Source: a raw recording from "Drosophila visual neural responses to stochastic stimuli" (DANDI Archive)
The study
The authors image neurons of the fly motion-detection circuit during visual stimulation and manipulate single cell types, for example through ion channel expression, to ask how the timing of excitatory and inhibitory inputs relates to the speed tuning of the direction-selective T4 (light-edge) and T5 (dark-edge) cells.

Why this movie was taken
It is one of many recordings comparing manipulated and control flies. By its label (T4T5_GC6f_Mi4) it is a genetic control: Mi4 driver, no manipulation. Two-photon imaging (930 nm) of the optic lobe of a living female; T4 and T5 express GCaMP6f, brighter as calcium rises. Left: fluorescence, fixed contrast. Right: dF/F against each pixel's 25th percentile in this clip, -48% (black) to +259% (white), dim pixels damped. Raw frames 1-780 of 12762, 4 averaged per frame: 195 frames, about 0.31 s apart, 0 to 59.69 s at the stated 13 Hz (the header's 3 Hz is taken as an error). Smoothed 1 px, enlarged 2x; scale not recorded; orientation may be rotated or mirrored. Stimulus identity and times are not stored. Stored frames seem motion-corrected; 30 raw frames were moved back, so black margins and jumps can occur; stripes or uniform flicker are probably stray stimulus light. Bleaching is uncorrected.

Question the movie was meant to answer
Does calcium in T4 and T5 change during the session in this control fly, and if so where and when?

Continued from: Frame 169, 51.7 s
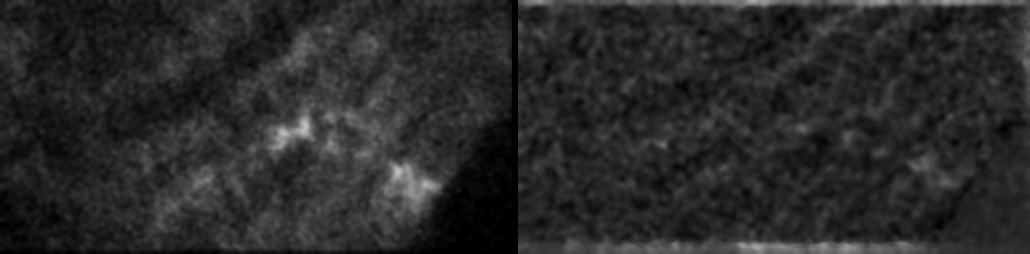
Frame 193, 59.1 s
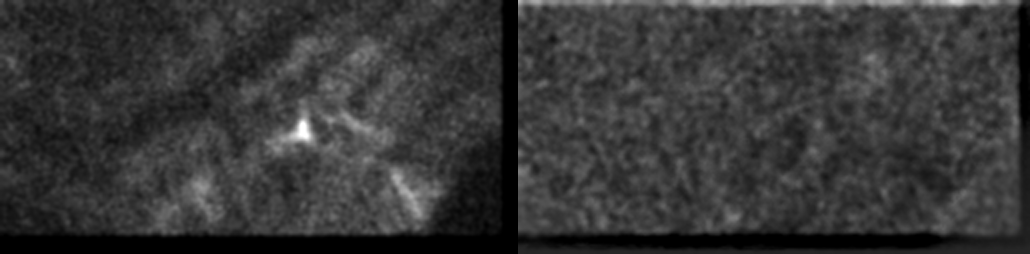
T4 and T5 give a few weak, brief responses in this interval, but nothing as strong as the episodes near 10 and 30.8 s. At 55.1-55.4 s a small patch beside the 10 s responder rises by about 55%, and a thin neurite between the branched process and the forked patch by about 45% until 56.3 s. As these fade, the diffuse patch below the branched process rises by about 20% at 56.6-56.9 s. It lies where similar patches rose at 7.7-8.3 and 32.0-32.6 s, each shortly before the stray light increased, so it may mark a recurring feature of the stimulus. The pair active near 30.8 s stays silent.

The forked patch's mild excess outlasts the edge deficit of 51.7 s, persisting at 52.9 s while the branched process holds its shape, and fades by 54.2 s. Small calcium entry there is plausible, though slight defocus could do the same.

From about 57.2 s the unlabelled region lightens and by 59.1 s dF/F has risen almost evenly across the field. This is the third slow rise of stray light, after those from 8.3 and 33.5 s, and not calcium. The brain moves too: the forked patch becomes a straight neurite and the branched process sharpens, resembling earlier depth changes. No paired bands appear, so motion correction has probably absorbed most of the sideways shift.

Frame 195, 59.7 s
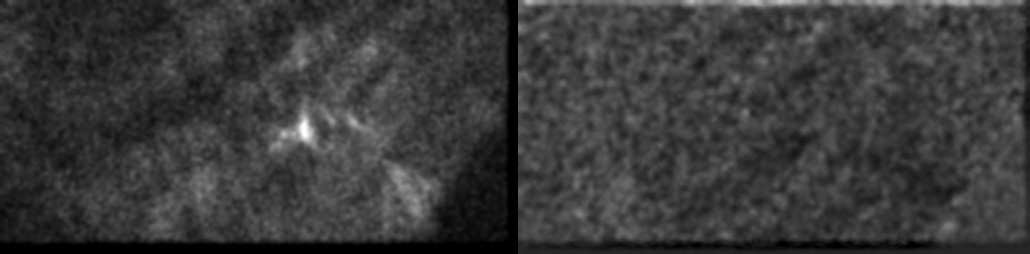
T4 and T5 end the clip near resting calcium while the brain returns from the displacement seen at 59.1 s. The forked patch goes from a straight neurite to a shorter, frayed one at 59.4 s and regains its spread arms by 59.7 s, while the wavy neurite blurs and then sharpens. The correction margin narrows at each step, which supports my reading that motion correction had absorbed most of the sideways shift. The thin edge excess and faint patches at 59.4 s have largely gone 0.3 s later, so they are probably imperfect alignment. The unlabelled region is still lightening, so the third rise of stray light continues.

For this first minute, calcium did change in this control fly, but locally and briefly: strongly in one process from about 8.9 to 12.6 s and in a linked pair of sites from 30.2 to 32.3 s, more weakly in that same pair at 11.1-11.7 s and in a few patches near 8, 32 and 55-57 s. Several of these fall near the onset of a rise in stray light, which suggests visual drive. Without stimulus records that remains an inference, and sparse activity here says nothing about Mi4's contribution.

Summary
T4 and T5 compute the direction of light and dark edges. From other work, T4 combines fast excitation with spatially offset inputs, including GABAergic Mi4 at the base of its dendrite, and T5 makes the equivalent comparison with other inputs [PMC6338461]. Depolarization admits calcium, which GCaMP6f reports.

Here most labelled neuropil stayed near resting calcium, as at 24.6 s. One process and its swelling filled from 8.9 to 10.2 s, stayed loaded to 11.7 s and were back near baseline by 12.9 s, with a small patch across the neuropil following the same course. A different pair of sites, beside the branched process and at the opposite border, rose together weakly at 11.1-11.7 s and strongly from 30.2 to 32.3 s. Weaker local rises came at 7.7-8.3, 32.0-32.6, 34.8 and 55.1-56.9 s.

The largest dF/F changes were not calcium. The neurites were displaced together at 10.5, 15.1, 16.3-16.9, 19.4, 22.5-23.1, 29.2 and 43.7 s, with another excursion near 59.1 s. They usually returned within about a second, probably because muscles pulled on the brain, though misplaced frames may contribute. Stray light also lifted the whole field slowly, by about 50% in dim tissue, from about 8.3 to 25 s, 33.5 to 50.5 s and again after 57 s.

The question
Answered for this minute. Calcium changed locally and transiently: in one process from 8.9 to about 12.6 s, best seen at 10.2 s, and in a linked pair of sites from 30.2 to 32.3 s. The in-register rest frame at 24.6 s shows how quiet the neuropil otherwise was. The frames at 15.1 and 43.7 s do not show widespread activation; bright neurites had moved over dim baseline, leaving paired bands.

Weak responses could hide under such movements, and sustained activity would be absorbed into the percentile baseline. T4, T5 and their layers cannot be separated, and stimulus times are missing. Two other control flies show almost the same slow course of stray light, so it very probably follows a shared stimulus. Their T4 and T5 respond much more strongly, mainly while the light rises or falls. Activity here is sparser, which may reflect the part of the neuropil and visual space in view. The clip covers only about 6% of the recording and does not test Mi4's role.

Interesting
First, the process near 10 s stayed loaded for about 2.5 s, and its rise began within about a second of the first increase in stray light. A slow edge crossing its receptive field could explain this, but the second and third light rises brought only weak signals there, of about 20-30%. I am fairly sure of the calcium rise, less sure of its visual cause. Aligning it to stimulus records and mapping the receptive field would test this.

Second, the two separate sites active near 30.8 s also rose together at 11.1-11.7 s, and their traces correlate closely over the minute (r about 0.88). Coincidence is unlikely; they are probably parts of one neuron or cells sharing input. They did not recur at a fixed phase of the stray light. Labelling single cells and correlating the sites over the whole session would separate the two readings.

Third, the brain made repeated, largely reversible excursions without evident T4/T5 activation afterwards. I am moderately confident that many were real, because depth changed too; a muscular cause is a guess. Simultaneous video of the proboscis and legs, a calcium-insensitive second fluorophore and volumetric imaging could identify the source and reveal any movement-related calcium signal.

